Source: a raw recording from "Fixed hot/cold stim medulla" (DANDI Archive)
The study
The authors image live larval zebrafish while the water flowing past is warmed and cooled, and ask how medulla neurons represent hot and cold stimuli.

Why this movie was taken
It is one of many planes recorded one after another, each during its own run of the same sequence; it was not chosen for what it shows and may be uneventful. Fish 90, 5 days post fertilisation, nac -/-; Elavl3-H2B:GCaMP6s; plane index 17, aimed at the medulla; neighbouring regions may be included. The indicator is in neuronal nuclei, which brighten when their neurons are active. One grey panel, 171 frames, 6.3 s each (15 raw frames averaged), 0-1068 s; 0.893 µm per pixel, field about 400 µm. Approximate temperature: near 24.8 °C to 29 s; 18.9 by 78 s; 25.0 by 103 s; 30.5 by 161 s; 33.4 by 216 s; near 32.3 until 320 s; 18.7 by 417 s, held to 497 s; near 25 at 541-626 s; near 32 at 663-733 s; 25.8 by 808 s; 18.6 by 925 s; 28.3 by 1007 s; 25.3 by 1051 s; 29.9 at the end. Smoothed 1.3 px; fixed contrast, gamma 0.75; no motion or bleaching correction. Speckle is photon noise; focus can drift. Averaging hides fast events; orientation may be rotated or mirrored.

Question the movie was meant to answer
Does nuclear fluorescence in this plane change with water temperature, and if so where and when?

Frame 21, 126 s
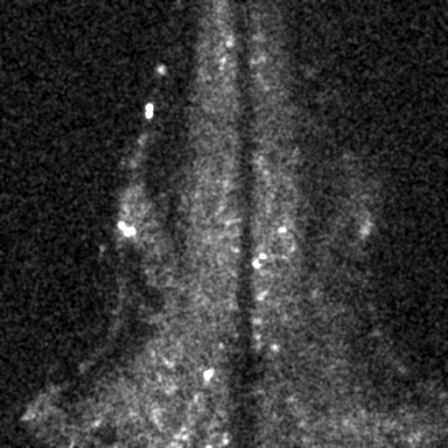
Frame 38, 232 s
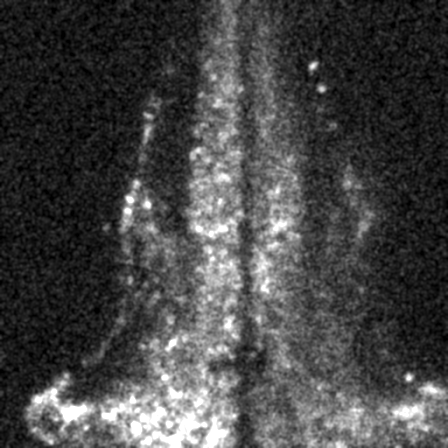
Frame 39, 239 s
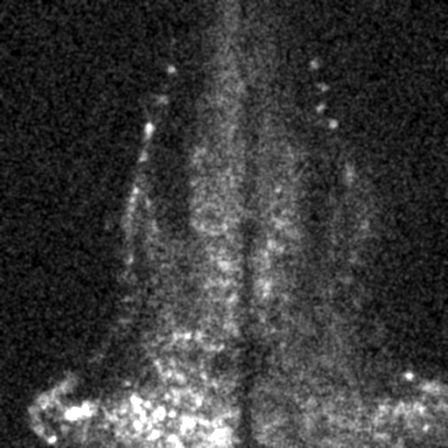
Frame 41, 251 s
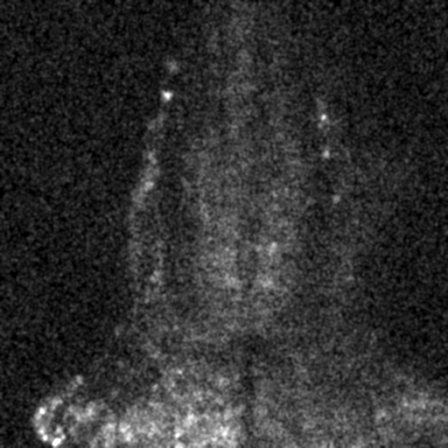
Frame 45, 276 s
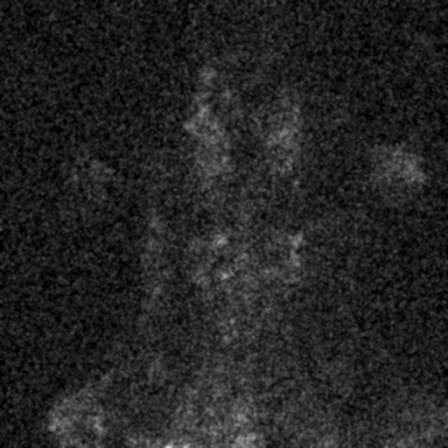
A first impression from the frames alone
Multi-site burst about 30 s after rewarming ends, while the water is near 24 °C. Many separated nuclei brighten within one averaged frame at 132 s and are still bright at 151 s, after the water has returned from 19 to 25 °C and before strong heating. The outlying bright pair on the same side is steady from 126 to 151 s, which argues against a simple focus jump. My summary records similar column rises after three cold-to-neutral rewarmings in a neighbouring plane. A delayed, history-dependent response (release from cold, rebound, or arousal triggered by rewarming) would be distinct from hot or cold coding. This plane provides only one trial, and spontaneous activity or a swim bout remains possible.

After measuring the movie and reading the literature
Hindbrain neurons light up after cold water rewarms
In one young zebrafish, many hindbrain neurons near the midline brightened about 25 seconds after chilled water had returned to neutral, and in a recording aimed at the neighbouring plane this followed all three rewarmings, although we cannot tell whether it signals relief from cold, warming, or renewed swimming, and focus drift adds to it.

The tests that would settle the meaning could not be run: there is no tail record, no calcium-insensitive label, no arrival at neutral temperature from hot at the same focus, and no usable repeat in a second fish. What follows concerns one fish and two planes.

The event is there. At 132-138 s separate nuclei brighten in the spinal-end columns (21 up, 0 down), mid-medulla (23 and 1) and rostral hindbrain (28 and 2), against little or mixed change earlier. It is less clean than described. Many nuclei were already climbing from 113 s, the frame overlaps heating onset at 135 s, and the pair used as a focus check is partly clipped. The plane is then lost.

The neighbouring plane supplies the repeat, and its pattern matches (r=0.73 in the columns, 0.11-0.43 when displaced). Nuclei chosen only on its first rewarming rise by more than 30% after the second (50/50) and third (49/50), a median 25 and 27 s after the water passes 25 °C. The second rise unfolds at constant 25.1 °C. Forty of 453 nuclei respond all three times, against 0.11 expected at random times. Cold-active cells in the same fish fall during the warming itself, so slow water exchange is unlikely to cause the delay.

Could the recording have produced it? Averaging over 6.3 s, smoothing and fixed contrast cannot create paired rises in separate nuclei, but they hide swim bouts, blur onset and clip bright cells. Focus drift is the real threat. In frames paired by flank-spot brightness, 47/50 nuclei are brighter by over 20% at 584 than 540 s, both at 24.9-25 °C, and 39/50 at 603 s than at 31 s, before any chilling. But independent anatomy shows the pairing is only partial (0.55-0.63, ceiling 0.73-0.78), and unselected sites brighten too, by roughly 11-29%. Chosen nuclei nearly double at the first pair (59 to 111), so focus probably contributes without being the whole cause.

The meaning is open. Few triple responders also rise at heating (6, 1 and 0 of 40), yet 22 of 50 column nuclei rise again at 176-195 s, and the falling-25 °C control is out of focus. Release from cold, slow warming and swimming or arousal all remain. The medial caudal position resembles swim-related reticulospinal cells (PMC10545542); that is inference.

Generality is unproved: planes 8 and 4 do not show it and fish 88 and 89 are indeterminate. The source paper was not located. Decisive next steps are tail tracking and neutral temperature reached from cold and hot at fixed focus, in several fish.

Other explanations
1) Release-from-cold or rebound coding (about 0.25). For: 3/3 rewarmings in z16; of 40 triple responders only 6, 1 and 0 also rise at the 135-161, 195-216 and 626-663 s warmings. Against: the first of those windows has a baseline already raised by rewarming 1; 22/50 column nuclei rise again at 176-195 s after heating; 35/50 are brighter in the later hot period than at falling 25 °C; every trial includes a warming ramp.
2) Slow or delayed warming response with adaptation or a preferred range (about 0.25). For: the second rise; slow nuclear indicator. Against: 41/50 have fallen by >20% after the 626-663 s warming, though the focus moved too.
3) Focus drift as sole cause (about 0.12). For: thermal z-drift is clear; paired frames are not fully equal; unselected sites brighten; the falling-25 °C frames are badly matched (flank correlation 0.40), so their quietness is not clean evidence. Against: individual nuclei roughly double while flank means change 11-21%.
4) Chance or spontaneous bout (about 0.04). 40/453 nuclei at all three rewarmings, versus mean 0.11 at random triples (p=0.0003) and 0 at three cooling or three heating times. Three trials of one recording, not three fish. Counted singly, heating windows also excite many nuclei (37, 103, 33), mostly different ones.
5) Heating onset at 135 s: may sharpen the z17 step; not required in z16.

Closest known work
Nearest opened: PMC10545542 (passages). Medial V2a reticulospinal neurons of the caudal medulla are active in forward swimming: similar location, but no temperature stimulus and genetically identified cells. It supports, but does not test, the locomotor reading.
PMC8996001 (passages): larvae cooled to about 11 °C with neural recordings and a recovery period; it is deep anaesthetic cooling, with calcium waves in pretectum and hindbrain, not mild 18-to-25 °C rewarming.
PMC12393609 and PMC4244806 (openings only, not read): brain-wide or nuclear calcium imaging with other aims.
Heat-response studies in larval zebrafish are recalled from memory only; two guessed PMC ids were not in the collection.
Left as new: a delayed brightening of paramedian medullary nuclei after cold-to-neutral rewarming, in one fish.

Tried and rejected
Fixed-threshold blob counts in the main movie were noise-dominated. Cross-rewarming map correlations (z16 0.58-0.65; F88 0.54-0.61; F89 0.40-0.57) were set aside for fish 88/89, where maps mostly share the switch-off of cold-active nuclei. In fish 88/89, 2/576 and 5/535 nuclei pass one triple criterion, and 3/576 and 6/535 another (p=0.057 and 0.022, uncorrected), but close-ups show different structures in focus, so they are not counted. z8 gave 1/479 (p=0.10) and z4 0/521. A registration swim proxy showed no increase but has no positive control. The first focus matching returned an empty set; it was redone and then checked with independent flank anatomy, which showed the matching is only partial.

